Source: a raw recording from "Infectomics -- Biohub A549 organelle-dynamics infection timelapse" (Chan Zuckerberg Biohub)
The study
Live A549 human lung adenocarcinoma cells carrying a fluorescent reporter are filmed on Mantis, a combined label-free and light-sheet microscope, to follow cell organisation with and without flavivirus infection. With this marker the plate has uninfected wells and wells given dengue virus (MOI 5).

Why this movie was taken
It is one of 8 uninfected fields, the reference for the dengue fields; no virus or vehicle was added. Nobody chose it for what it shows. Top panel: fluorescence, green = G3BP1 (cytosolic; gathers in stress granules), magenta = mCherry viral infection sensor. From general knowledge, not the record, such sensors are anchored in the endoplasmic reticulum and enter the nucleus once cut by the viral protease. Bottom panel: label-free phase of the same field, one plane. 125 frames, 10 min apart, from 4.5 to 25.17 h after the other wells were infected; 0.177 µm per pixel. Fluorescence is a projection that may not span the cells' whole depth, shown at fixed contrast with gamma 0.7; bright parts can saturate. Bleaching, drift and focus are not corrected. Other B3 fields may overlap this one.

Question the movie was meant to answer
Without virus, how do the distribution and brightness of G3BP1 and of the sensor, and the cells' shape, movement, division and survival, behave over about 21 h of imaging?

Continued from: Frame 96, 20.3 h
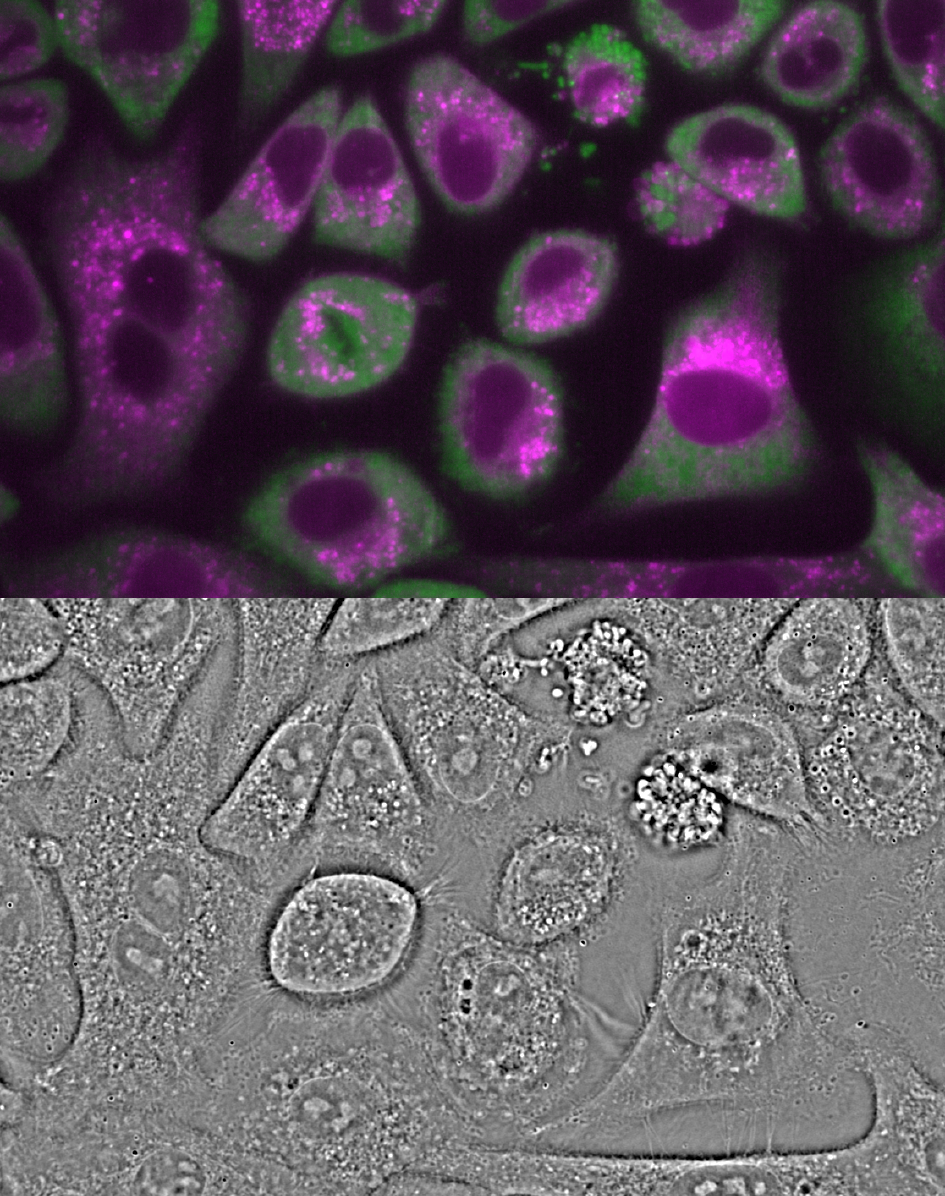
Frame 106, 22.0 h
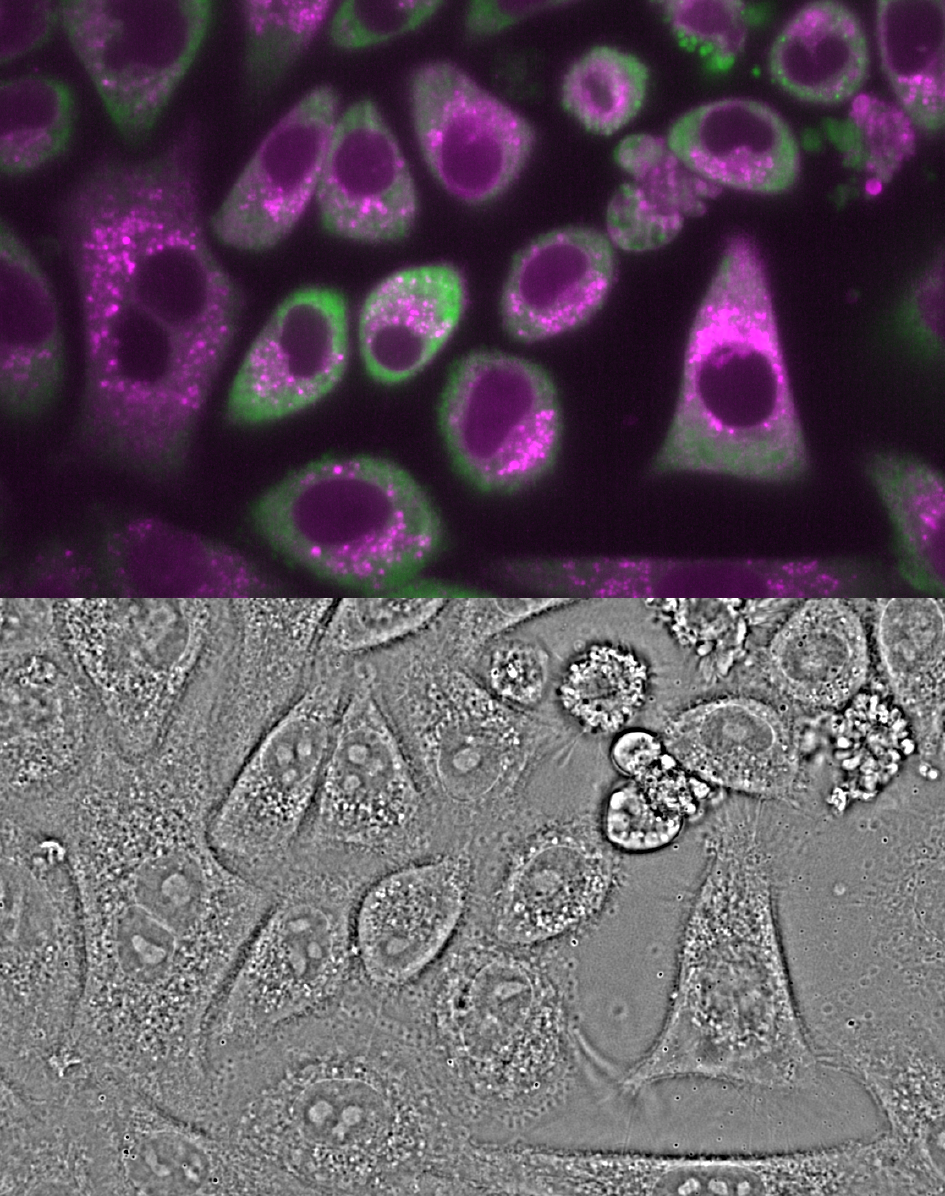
Death is spreading through the upper-right cells while division continues. The cell at the right edge, intact at 20.3 h, is blebbing by 20.5 h. A top-edge cell follows by about 21.0 h with G3BP1-filled blebs, making five collapses. Their clustering hints at a shared local cause, perhaps signals from dying neighbours or light stress, but neither is tested. The second remnant widens from about 15 to 19 µm as its fine blebs swell into smooth balloons by 22.0 h, suggesting failing volume control, as in secondary necrosis.

The rounded survivor between the two newest collapses gains discrete G3BP1 foci from about 21.2 h, roughly ten by 21.7 h. They ring an intact nucleus and phase shows no folds there, so they are plausible stress granules, perhaps a response to the same stress.

The mitotic cell splits by 20.7 h. Its daughters re-form nuclei that exclude G3BP1; one flattens while the other stays lens-shaped.

The spindle cell's nucleus loses over half its diffuse sensor between 21.8 and 22.0 h, as the cell narrows and diffuse sensor rises in its tip. Nuclear contents have probably leaked out, through envelope breakdown entering mitosis or early death; the dark region still excludes G3BP1.

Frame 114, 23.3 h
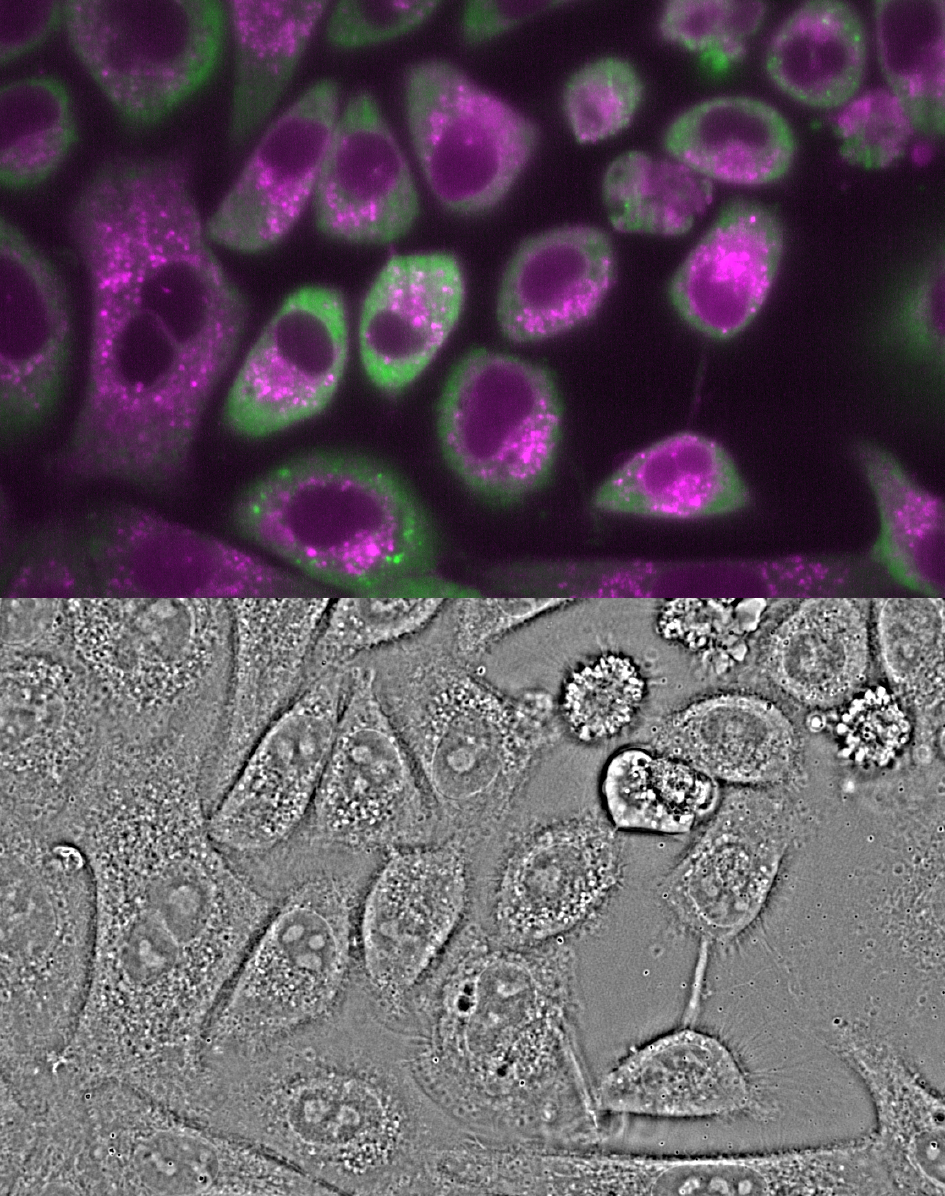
The spindle cell has divided, settling the question left at 22.0 h: its nuclear sensor escaped through mitotic envelope breakdown, not early death. It rounds by 22.2 h, trailing retraction fibres, with a central zone depleted of sensor where the chromosomes should lie. A waist appears by 22.5 h and two daughters by 22.7 h. Their blebs smooth away by 22.8 h, as expected from transient cortical contraction during cytokinesis, unlike the persistent blebbing of dying cells. The daughters then flatten and crawl apart, stretching a thin bridge to about 16 µm; abscission is not yet visible. Sensor refills both nuclei, and the lower one looks two-lobed, possibly from uneven envelope reassembly.

The flat cell at the lower centre switches on bright G3BP1 foci between 22.0 and 22.2 h. About twenty are present by 22.5 h, a few of them large, and many remain. Phase shows no matching folds around its intact nucleus, so these are probably stress granules, joining the foci that persist in the rounded upper-right cell. No RNA or second granule marker confirms them.

The second remnant's balloons merge into one vacuolated mass, supporting late membrane failure.

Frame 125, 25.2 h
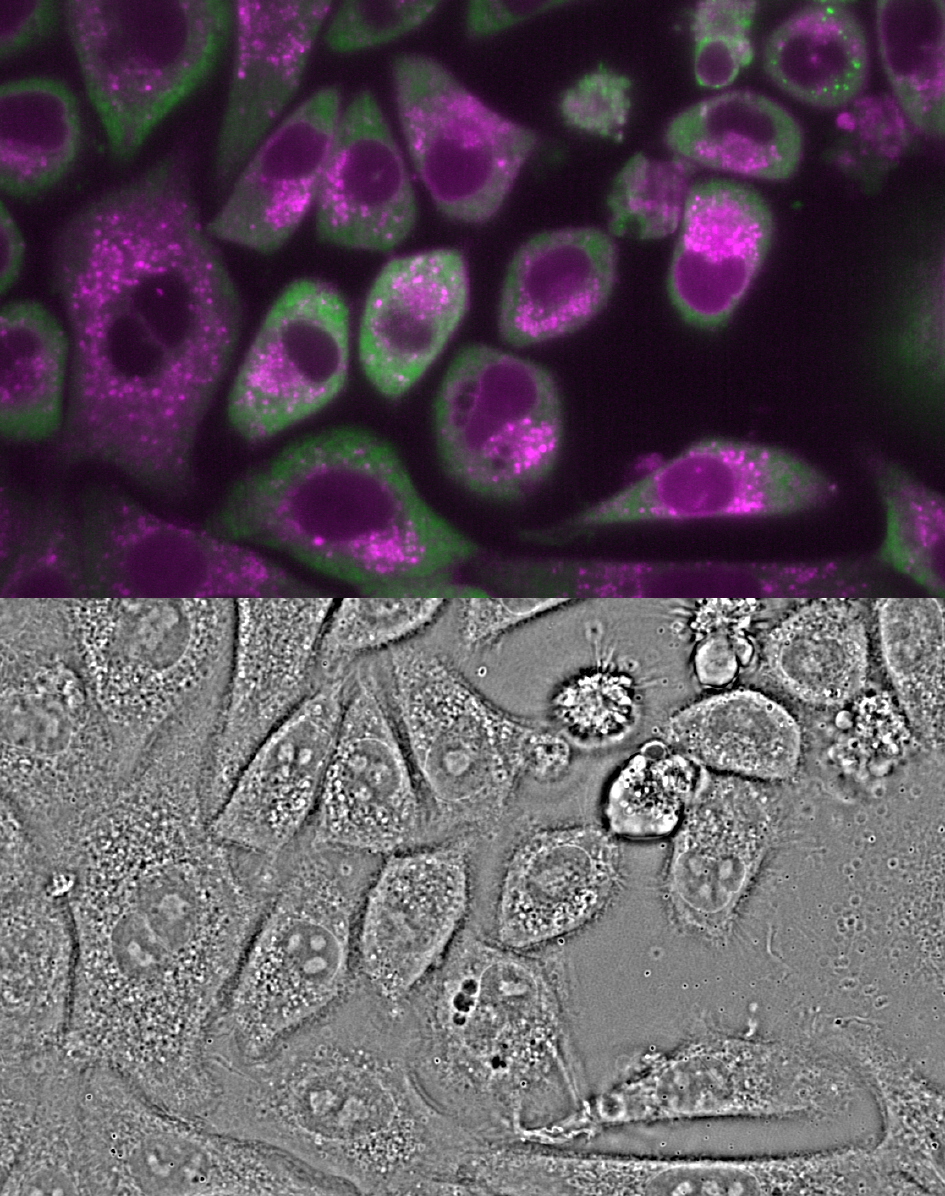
The spindle cell's daughters have separated, about 1.6–1.8 h after division: their bridge stretches to about 20 µm and thins, is still faintly present at 24.3 h and is gone by 24.5 h. Abscission or rupture as they pull apart could explain this. The lower daughter elongates, while the upper packs its sensor puncta behind the nucleus, away from its sister, probably around its centrosome. Another division occurs at the left edge, where a flat cell rounds by 24.0 h and two daughters lie by 24.3–24.5 h.

The lower-centre cell's G3BP1 foci dissolve by about 24.3 h, roughly two hours after they formed, and it survives with smooth G3BP1, as expected for transient stress granules. Those in the rounded upper-right cell persist and brighten around an intact nucleus. Uninfected cells may therefore form occasional granules, a caution for the dengue wells.

No new collapse occurs. The top-edge remnant grows a smooth balloon and the right-edge one dims and loosens, suggesting progressive membrane failure. Marker-free vacuoles or droplets become clearer beside the lower central cell's nucleus, without visible loss of viability.

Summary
These uninfected A549 cells crawl, divide and sometimes die while both reporters largely keep their compartments. G3BP1 stays cytosolic. The sensor sits in perinuclear puncta, with a diffuse nuclear pool that differs between cells. Mitosis mixes these pools when the envelope breaks down, and daughters rebuild them: sensor re-enters the nuclei within about 10 minutes of the split while G3BP1 stays out (6.8–7.0 h). Eight divisions are visible, from 5.2 to 24.5 h, and a ninth is probable at the lower edge at 17.8–18.5 h. At the gap, cells ruffle and withdraw, probably through actin assembly and contraction. The spindle cell bridged it at 10.0 h, let go by 11.5 h, turned, divided at 22.7 h, and its daughters separated by 24.5 h. From 14.7 h, five cells on the upper and right side collapsed into blebs, probably by apoptosis, the last at about 21.0 h. Their remnants shrank, loosened or ballooned, and one disappeared. Just after the last collapses two surviving cells formed G3BP1 foci. By 25.2 h that side is sparser and many survivors look compact, but most remain attached with intact nuclei.

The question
Largely. Distribution is clear: G3BP1 is mostly smooth, and many uninfected nuclei contain sensor from 4.5 h onward, so only a change within a non-dividing cell would suggest cleavage. Shape, movement and division are well shown (10.0, 14.8, 18.7 and 25.2 h), as are the five collapses, though their cause is not. G3BP1 foci appear in one cell from 21.2 h to the end and in another from 22.2 to 24.3 h, so late granules cannot serve alone as a sign of infection. Brightness is only partly answered. G3BP1 signal falls by about half, fastest early. It falls to a similar degree in three other uninfected fields and one dengue field, so bleaching is likelier than biological loss. The sensor shows no such fall, but its background steps at about 8.3 and 16.5 h, its brightest parts saturate, and the section shifts at 16.8 h, so small changes cannot be read. One field cannot give typical rates.

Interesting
1. Deaths are late and clustered; another field of this well also had a collapse, between 21.0 and 22.7 h. Signals from dying cells, light stress or exhausted medium could contribute. I am confident in the collapses, less in apoptosis, and unsure of the cause. Test with caspase and membrane-integrity dyes, caspase inhibition, lower light doses and unimaged wells, mapping deaths across fields.

2. G3BP1 foci appear in a rounded upper-right cell within about half an hour of the collapse beside it, then in a flat survivor, where about twenty foci form in 20 minutes and dissolve two hours later. Similar late foci seem present in another field of this well. Phase shows no folds at these sites, so stress granules are likely; confidence is moderate because nothing else marks them. Stressed cells can send signals that induce G3BP1 granules in neighbours, as shown for virus-infected cultures, and those granules resist cycloheximide (PMC8976915). Test with TIA1 and poly(A) RNA co-staining, cycloheximide (which should dissolve canonical granules), conditioned medium from dying cells, and reduced light.

3. The binucleate cell never divided in about 21 h while neighbours did. It could be arrested as a tetraploid: A549 cells retain wild-type p53, which extra centrosomes can activate (PMC5287111). But other work finds no arrest when cytokinesis fails without drug damage (PMC554097), and in another field of this well a binucleate cell did enter mitosis and apparently gave three cells. Arrest is therefore a guess, and a long cycle is as plausible. Test with longer filming, a FUCCI cell-cycle reporter, p21 staining and p53 knockdown.

